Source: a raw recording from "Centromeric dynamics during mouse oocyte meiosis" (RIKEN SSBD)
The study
The collection holds confocal time-lapses of mouse oocytes in meiosis, concerning SUMO, PIAS ligases, Sgo2 and PP2A at centromeres, and centromeric cohesion.

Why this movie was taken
It is one of several recordings of oocytes expressing a construct known only from its folder name, UBC9, the SUMO-conjugating enzyme; related sets show tagged SUMO2 and SUMO3. It was not chosen for what it shows and may be uneventful. Green is probably tagged UBC9; magenta is unnamed for this set but is probably H2B-mCherry, marking chromosomes. No drug or other treatment is stated. It is a single panel of 112 frames about 6.62 min apart, from 0 to 734.3 min, in a 30 µm field (0.085 µm per pixel). The stage at time 0 is not recorded, and this is probably one of two consecutive parts. Each frame is a maximum projection of 10 planes 2.7 µm apart, so depth is lost and objects can overlap. Images are smoothed (gamma 0.8), contrast is fixed per channel for this movie alone, and bleaching is uncorrected. A weak channel may show mostly background. Whole-field jumps are probably the microscope re-centring.
Question the movie was meant to answer (inferred): where is the green signal relative to the chromosomes, and do its distribution and the chromosomes' arrangement change over time?

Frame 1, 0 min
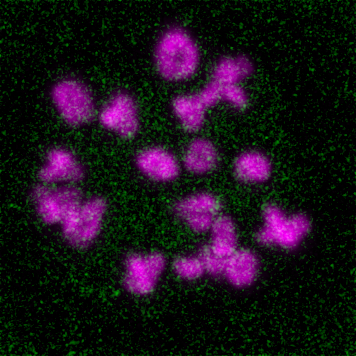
This is a mouse oocyte in meiosis I, its chromosomes marked by what is probably H2B-mCherry. Each of its 20 bivalents is a pair of homologues joined by crossovers and held by cohesin along the sister arms. After germinal vesicle breakdown, a spindle assembles without centrosomes, gathers the bivalents and gradually bi-orients them; at anaphase I, separase cuts arm cohesin while Sgo2–PP2A protects the centromeric pool. UBC9 is the only SUMO E2 enzyme: it passes SUMO to substrates, often guided by PIAS ligases. The recording asks whether UBC9 concentrates at chromosomes or centromeres as they rearrange.

The bivalents are already condensed, individual and dispersed over roughly 23 µm, with no plate visible from this angle, so the oocyte is probably in prometaphase I; a belt or broad plate seen end-on could look similar, and nothing here dates breakdown. One bivalent encloses a small hole, as expected of a ring joined by two crossovers, and others are lobed or cross-like. Fewer than 20 bodies can be separated, because some overlap in projection.

The probable UBC9 signal is weak but not uniform: it fills a round territory that coincides with the chromosome set, including the spaces between bivalents, and falls by about half within a few micrometres of its edge. That could be the forming spindle, whose neighbourhood in other mouse oocytes is ringed by ER-derived vesicles and mitochondria (PMC6959240), so exclusion by organelles rather than binding may shape it. A few small brighter patches lie on bivalents, but none can be assigned to a centromere.

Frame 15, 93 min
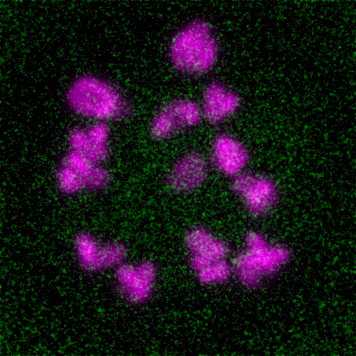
The bivalents are still being repositioned rather than drawn into a compact plate. Early on, mainly in the first 33 min, a bivalent near the centre travelled about 3–4 µm relative to the set to join others on one flank, opening a chromosome-poor interior. Thereafter the neighbours shifted more slowly, and one faint bivalent came to lie inside that gap by 79 min. The group narrowed modestly across one axis, to about 20 µm. The bivalent with the hole showed lobed, then rounded outlines, as expected if it was turning.

In mouse oocytes generally, microtubules first form a spherical, apolar spindle, and bivalents move along its surface toward the rim of the future equator, making a "prometaphase belt" (PMC12457643); this loose ring may be one, but no spindle is labelled.

Probable UBC9 still fills the round territory spanned by the bivalents and drops at its border, so the rearrangement left this pool in place. One bivalent cluster at the margin also kept a UBC9 patch brighter than other chromosomes of similar H2B signal in most frames. It could be local recruitment or stacked chromosomes in projection; it is not resolved as a centromere, and the other bivalents show no lasting foci.

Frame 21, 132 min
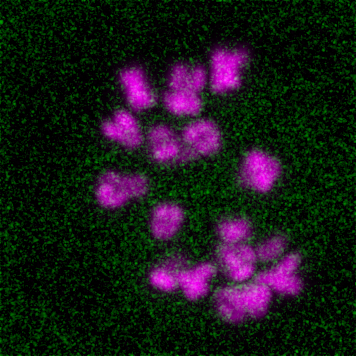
The bivalents are still being turned and regrouped without congressing, as expected while attachments to a forming spindle are unstable. Up to about 119 min, neighbours mostly moved together, although one bivalent from a flank joined the cluster at one end. The fastest change came between 119 and 126 min, when a touching chain on the opposite flank broke up and its members spread inward, too quickly to trace each one. The set is now two looser groups with a sparse middle, slightly narrower (about 18 µm) but still about 23 µm long, so the ring, and with it the belt reading, is less convincing.

A broad oval bivalent in the chain became a narrow, brighter rod, probably a ring bivalent turning edge-on. Shifting microtubule attachments or pushing by chromosome-arm kinesins could produce such turns; neither is visible.

Probable UBC9 remains clearly higher across the chromosome territory, gaps included, than just outside it. The brighter patch at the marginal cluster persists to 132 min as its bivalents regroup, while the others gain no foci as they reorient.

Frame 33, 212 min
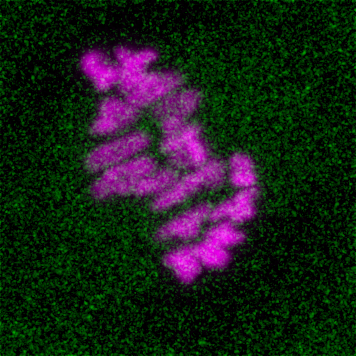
The oocyte now appears to be imposing a spindle axis on its bivalents, as expected while bipolarity and bi-orientation are being established. Until about 159 min they stayed compact and regrouped, partly filling the sparse middle. From about 172 min several lengthened, and by 198–212 min many central ones were nearly parallel rods, some 5–6 µm long, lying across a band about 20 µm long and 10–13 µm wide. Opposing pulls on homologous kinetochores, resisted by crossovers and arm cohesin, would stretch bivalents this way. The whole array tilting from end-on toward side-on could also contribute, as the rods look fainter than the compact bodies did.

Bivalents at both ends remain compact and variously angled. In other mouse oocytes, bivalents in the inner region of the equator stretch before those at its rim (PMC12457643), which fits this pattern. The band is still staggered, so this is probably late prometaphase, not a finished metaphase plate. No homologues have separated.

Probable UBC9 now occupies a rounded zone that overlaps the rods and extends beyond both broad faces of the band, with darker cytoplasm beyond its ends. It lies where a bipolarizing spindle would be, although no spindle is labelled. No foci mark the rod ends.

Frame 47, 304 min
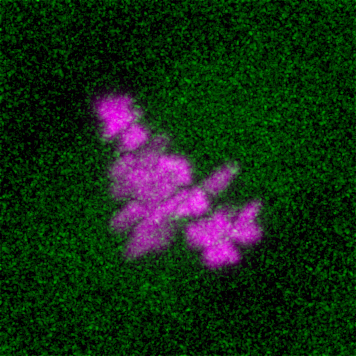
The oocyte has drawn most of its bivalents into a metaphase I plate. The interior gap closed by about 245 min, and the rods packed side by side across a band that narrowed to roughly 8 µm at its middle by 291 min, as expected when opposing kinetochore pulls balance. Compact, bright bivalents remained at both ends; one end group became distinct around 271 min. They may be rim bivalents that are less stretched, or parts of a plate tilted toward the viewer.

Between 291 and 304 min that end group loosened, and a rod came to project several micrometres from one broad face. A bivalent off balance or correcting its attachments is plausible. Without coordinated separation of homologues, this is not anaphase.

Probable UBC9 is elongating along the presumed spindle axis: it stays high beside both broad faces, more so beside one of them, and low beyond the plate's ends. This strengthens the case for spindle-region enrichment, although the spindle is unlabelled. The projecting rod's tip carries a faint spot at 304 min; mouse centromeres lie near chromosome ends, but one noisy frame cannot establish recruitment.

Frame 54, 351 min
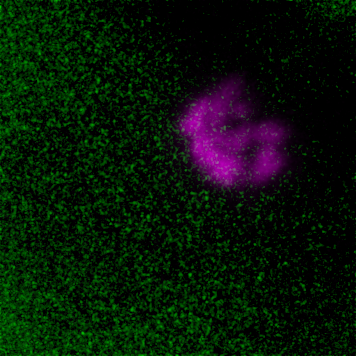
The oocyte has gone through anaphase I. Between 311 and 318 min the plate split across its width into two sets about 11 µm apart, and by 331 min they were roughly 28 µm apart along the axis of the earlier rods. Such coordinated separation implies that APC/C activation released separase to cut arm cohesin; spared centromeric cohesin should keep sisters paired. The bright end groups divided along with the rest, so they were probably parts of a tilted plate.

One set left the field. The other retained a curved, open arrangement while its chromosomes merged into a tighter mass by 344 min, as expected entering telophase. Polar body extrusion is likely, but no cell boundary shows which set is retained in the oocyte.

Probable UBC9 drew out into two lobes as the homologues parted. It was highest around the set that left, intermediate in a narrower bridge between the sets through 337 min, similar or slightly lower around the retained set, and lowest beside the bridge. A spindle and midzone flanked by UBC9-poor cytoplasm would look like this, though depth could explain the difference between the sets. No lasting centromeric foci appeared. The dimmer, blurred chromosomes at 351 min suggest focus loss, so the darkness around them is not evidence of UBC9 loss.

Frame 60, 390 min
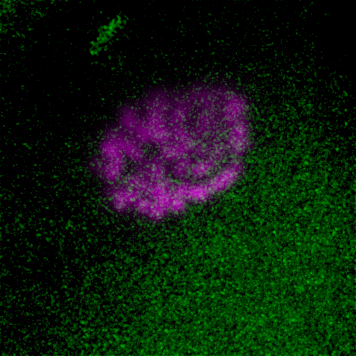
The retained chromosome set is opening out after telophase I, probably as its condensed dyads begin to spread around a new meiosis II spindle, since mouse oocytes normally skip interphase between divisions. It widened from about 9.5 to 13 µm, mostly between 351 and 377 min, then changed little. The compact curve gave way to a broad patch of dyad-sized lumps with small gaps and a brighter partial rim. The lumps argue against full decompaction, although blur hides individual dyads. The probable H2B signal recovers as the set widens, so part of the change may be the set returning to the imaged depth or tilting.

From 364 min, the set lies beside a brighter, diffuse UBC9 region, probably cytoplasm, with darkness on its other side. It could be beneath the oocyte cortex or in a polar body; no membrane decides this. Faint UBC9 grain overlaps the chromatin, especially by 390 min, but overlap in projection could explain it, and no centromeric foci appear. A separate rod about 4 µm long and 1 µm wide at 390 min carries UBC9 without chromosome signal, in the dark gap outside this cytoplasm. It could be a midbody remnant, but nothing traces it to the division site.

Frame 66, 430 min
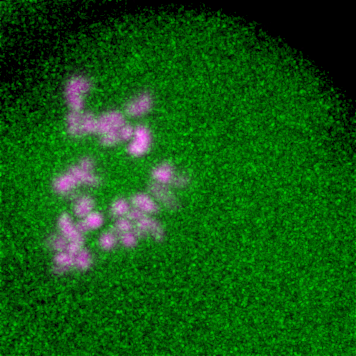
The oocyte is entering meiosis II: the retained set has resolved into compact, condensed dyads that are being rearranged, probably around a new spindle. Gaps opened through 404 min, and by 410–417 min distinct dyads surrounded a chromosome-poor interior. This became a C-shaped arc at 423 min, then broke within one frame into looser groups spanning about 17 µm. Forming microtubules probably push and turn the dyads as in prometaphase I, although no spindle is labelled. Paired lobes in some bodies fit sisters still joined by protected centromeric cohesin.

A broad cell edge now bounds UBC9-containing cytoplasm larger than a polar body would be, so this set is probably in the oocyte. Limited focus probably blurred the dyads earlier.

UBC9 fills the cytoplasm and is modestly higher in the interior gap and between dyads than in the cytoplasm just around them, without lasting centromeric foci. Its overall rise probably reflects imaging deeper into the cell more than recruitment. The rod gave way to ragged UBC9 patches that lay in or beside the dark gap outside the oocyte through 417 min, next to a second, weaker UBC9-containing area, then left view. A remnant between the oocyte and a polar body would lie there, but its midbody identity is unsettled.

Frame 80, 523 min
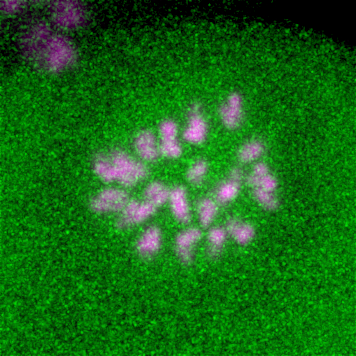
The oocyte is gathering its dyads into a prometaphase II arrangement. By 463 min the scattered groups and outlying dyads had drawn into a loose ring, clearest at 483–503 min, when many dyads pointed radially around a gap in a set about 16 µm across. The gap was never fully empty: several dyads already lay across one half of the interior. This suits dyads arrayed around a forming spindle and viewed nearly end-on, with arms pushed outward, though no spindle is labelled. From 509 min the remaining gap filled, and by 523 min dyads occupied much of it, by congression or by tilting of the array. About 18 bodies are distinguishable, some probably overlapping, close to the 20 dyads expected; sisters have not separated.

Separate chromosome clumps have lain just outside the oocyte edge since about 437 min. They are almost certainly the first polar body's set, which confirms that the tracked set stayed in the oocyte.

UBC9 is clearly higher inside and between the dyads than in a darker zone around them, and recovers only partly deeper in the cytoplasm. It may mark the spindle region, but no centromeric foci persist. It is faint around the polar body chromosomes, possibly because of depth.

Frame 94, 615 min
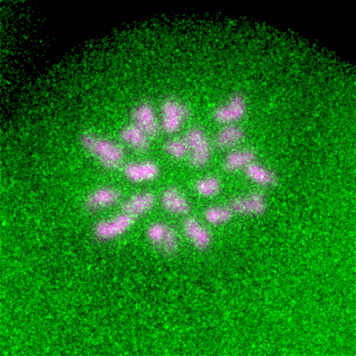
The oocyte has probably brought its dyads onto a metaphase II plate, seen nearly end-on, and is holding them there. An overlapping pair on one flank was resolved into separate dyads at 549 min, overlapped again at 562 min and parted once more, and from 556 min the set kept a rosette, with outer dyads mostly pointing radially and others filling the interior. The outline stayed about 16 by 14 µm, so congression explains the filled centre better than the tilting I offered at 523 min. About 20 bodies are now distinguishable, matching the expected dyad number, though overlap makes the count approximate.

Dyads still shift and turn locally, as dynamic kinetochore attachments would allow, but sisters do not separate in a coordinated way. Mouse eggs normally arrest here because Emi2 inhibits APC/C, which leaves separase inhibited and centromeric cohesin uncut; longer observation would be needed to show arrest.

UBC9 remains higher among the dyads than in a darker zone a few micrometres wide around them, and rises again farther into the oocyte. That is consistent with spindle-region enrichment, or with organelles around the spindle excluding UBC9, but no centromeric foci persist. The polar body chromosomes left view by about 569 min.

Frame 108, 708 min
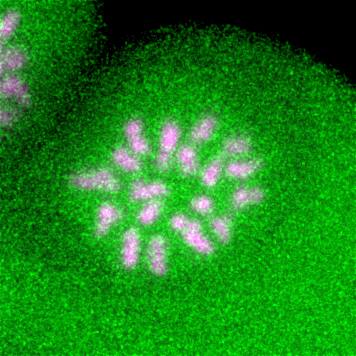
The oocyte is holding its dyads on the probable metaphase II plate, strengthening the case for arrest. Since 556 min the rosette has lasted about 150 min, and its outline is still about 16 by 14 µm, with roughly 18–20 bodies separable. Outer dyads point radially and inner ones shift or turn among much the same neighbours. On one flank, two dyads overlapped around 662 min and were distinct again by 695 min, so this was jostling rather than sister separation. Balanced kinetochore pulls and uncut centromeric cohesin would maintain this state. In other mouse oocytes that cohesin is not robustly protected in metaphase II, and inhibition of separase is what keeps it intact (PMC12436617).

From about 648 min a UBC9-containing body, probably the first polar body, moved into view beside the oocyte, showing condensed chromosome clumps by 701 min. The oocyte turning or the polar body shifting could explain this. The faint UBC9 around its chromosomes at 523 min therefore probably reflected depth, not absence.

UBC9 remains higher among the dyads than in a darker surrounding zone, but cytoplasm farther into the oocyte is nearly as bright. This is consistent with spindle-region enrichment or with a UBC9-poor shell around the spindle, still without centromeric foci.

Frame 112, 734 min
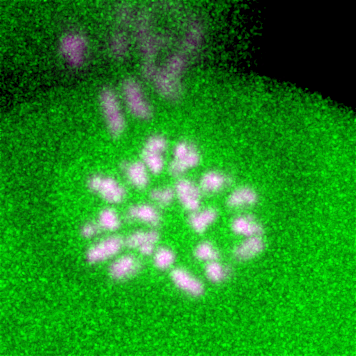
The oocyte is still holding its dyads at the probable metaphase II plate when the recording ends, about 180 min after the rosette settled, as expected of an arrested egg, with no sign of anaphase II. About 20 bodies remain within roughly 15 by 14 µm. The radial pattern holds through 728 min; by 734 min several outer dyads have shortened or turned, perhaps through a slight tilt of the spindle or local jostling.

The first polar body's chromosomes swept alongside the oocyte toward the plate, as a loose clump and three separate condensed rods. Two rods now overlie oocyte cytoplasm, but they moved with the clump and have weaker probable H2B signal than the dyads, so the polar body probably overlaps the oocyte in projection. Turning of the oocyte or polar body could cause this. The clump's final fading is probably focus loss.

UBC9 stays cytoplasmic, higher among the dyads than just around them but only modestly above the deeper cytoplasm through 721 min. This is consistent with spindle-region enrichment or a UBC9-poor shell around the spindle. No centromere-like pattern of foci held across the chromosomes in either division; the one lasting patch, on a marginal bivalent cluster in early meiosis I, could not be assigned to a centromere, and weak or brief binding could be missed.

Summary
A mouse oocyte halves its chromosome number by releasing arm cohesin at anaphase I while protecting centromeric cohesin, so sister chromatids stay paired until meiosis II. This oocyte began with scattered, condensed bivalents (0 min), which regrouped through about 159 min. From 172–212 min many became parallel rods, as expected under bipolar tension, and they packed into a plate by about 304 min. Homologues separated at 311–318 min. One set left the field. The retained set looked blurred at 351–390 min while it spread, resolved into condensed dyads by 410–417 min and formed a loose ring by 463–503 min. From 556 min to the end at 734 min the dyads held a rosette, probably a metaphase II plate seen nearly end-on. About 20 bodies and no coordinated sister separation fit centromeric cohesin spared in meiosis I and then kept uncut by separase inhibition during Emi2-dependent arrest, although none of these was labelled or tested. In other mouse oocytes that cohesin is not robustly protected in metaphase II (PMC12436617). The first polar body's condensed chromosomes later came to lie beside, and probably over, the oocyte.

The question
The movie answers partly. Chromosome rearrangement is clear: scattered bivalents (0 min), elongated rods (212 min), separation (311–331 min), a dyad ring (490 min) and a lasting rosette (556–734 min). Probable UBC9 is cytoplasmic and higher in the region the chromosomes occupy, from the first frame. It fills a round territory around the scattered bivalents (0–172 min), extends beyond both broad faces of the plate (185–311 min), forms two lobes joined by a bridge at anaphase, highest around the departing set (318–337 min), and is higher among the dyads than in a darker zone around them (417–728 min), though deeper oocyte cytoplasm is nearly as bright late on. This follows the presumed spindle region. An oocyte with non-conjugatable tagged SUMO3 fills a similar territory at 0 min, so at least the early zone need not mean UBC9 binding; organelles crowded around the spindle may exclude the protein. One marginal bivalent cluster kept a brighter UBC9 patch in most frames to about 185 min, but it was not resolved as a centromere, and no foci appeared across the set. In the conjugatable SUMO2 oocyte, discrete foci on many chromosomes are easy to see at 0–46 min, so comparably strong UBC9 foci would have been visible here; weak or brief binding cannot be excluded. The identity of both labels is also inferred.

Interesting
1. The UBC9 signal rises several-fold, already climbing steadily from 0 to 311 min and again from 423 to 734 min, despite uncorrected bleaching. Two other UBC9 oocytes rise by a similar amount although their divisions are timed differently. Continued expression is therefore likely, with depth adding sharp dips such as that at 351–390 min. Whole-oocyte intensity in full stacks, with a co-expressed inert fluorescent protein and translation blocked after the construct has been expressed, would separate these.

2. A rod about 4 µm long carried UBC9 signal without detectable chromosome signal at 390 min, and ragged patches remained in or beside the gap outside the oocyte through 417 min. It could be a midbody remnant that retains SUMO machinery after meiosis I. Another UBC9 oocyte shows a bright UBC9 bar between its cytoplasm and a chromosome mass that is probably the polar body's, about 100 min after anaphase, which makes this more plausible. My confidence is still low to moderate, because the rod was not traced to the division site. Tubulin and a midbody marker such as MKLP1, plus SUMO2/3 staining, would test this.

3. Some polar body chromosomes remained separate, condensed rods at 734 min, over 400 min after anaphase I. The polar body may keep an M-phase-like state alongside the oocyte. Condensation is fairly certain, the cell-cycle state is not. A CDK1 activity sensor and lamin and tubulin labels would test it.

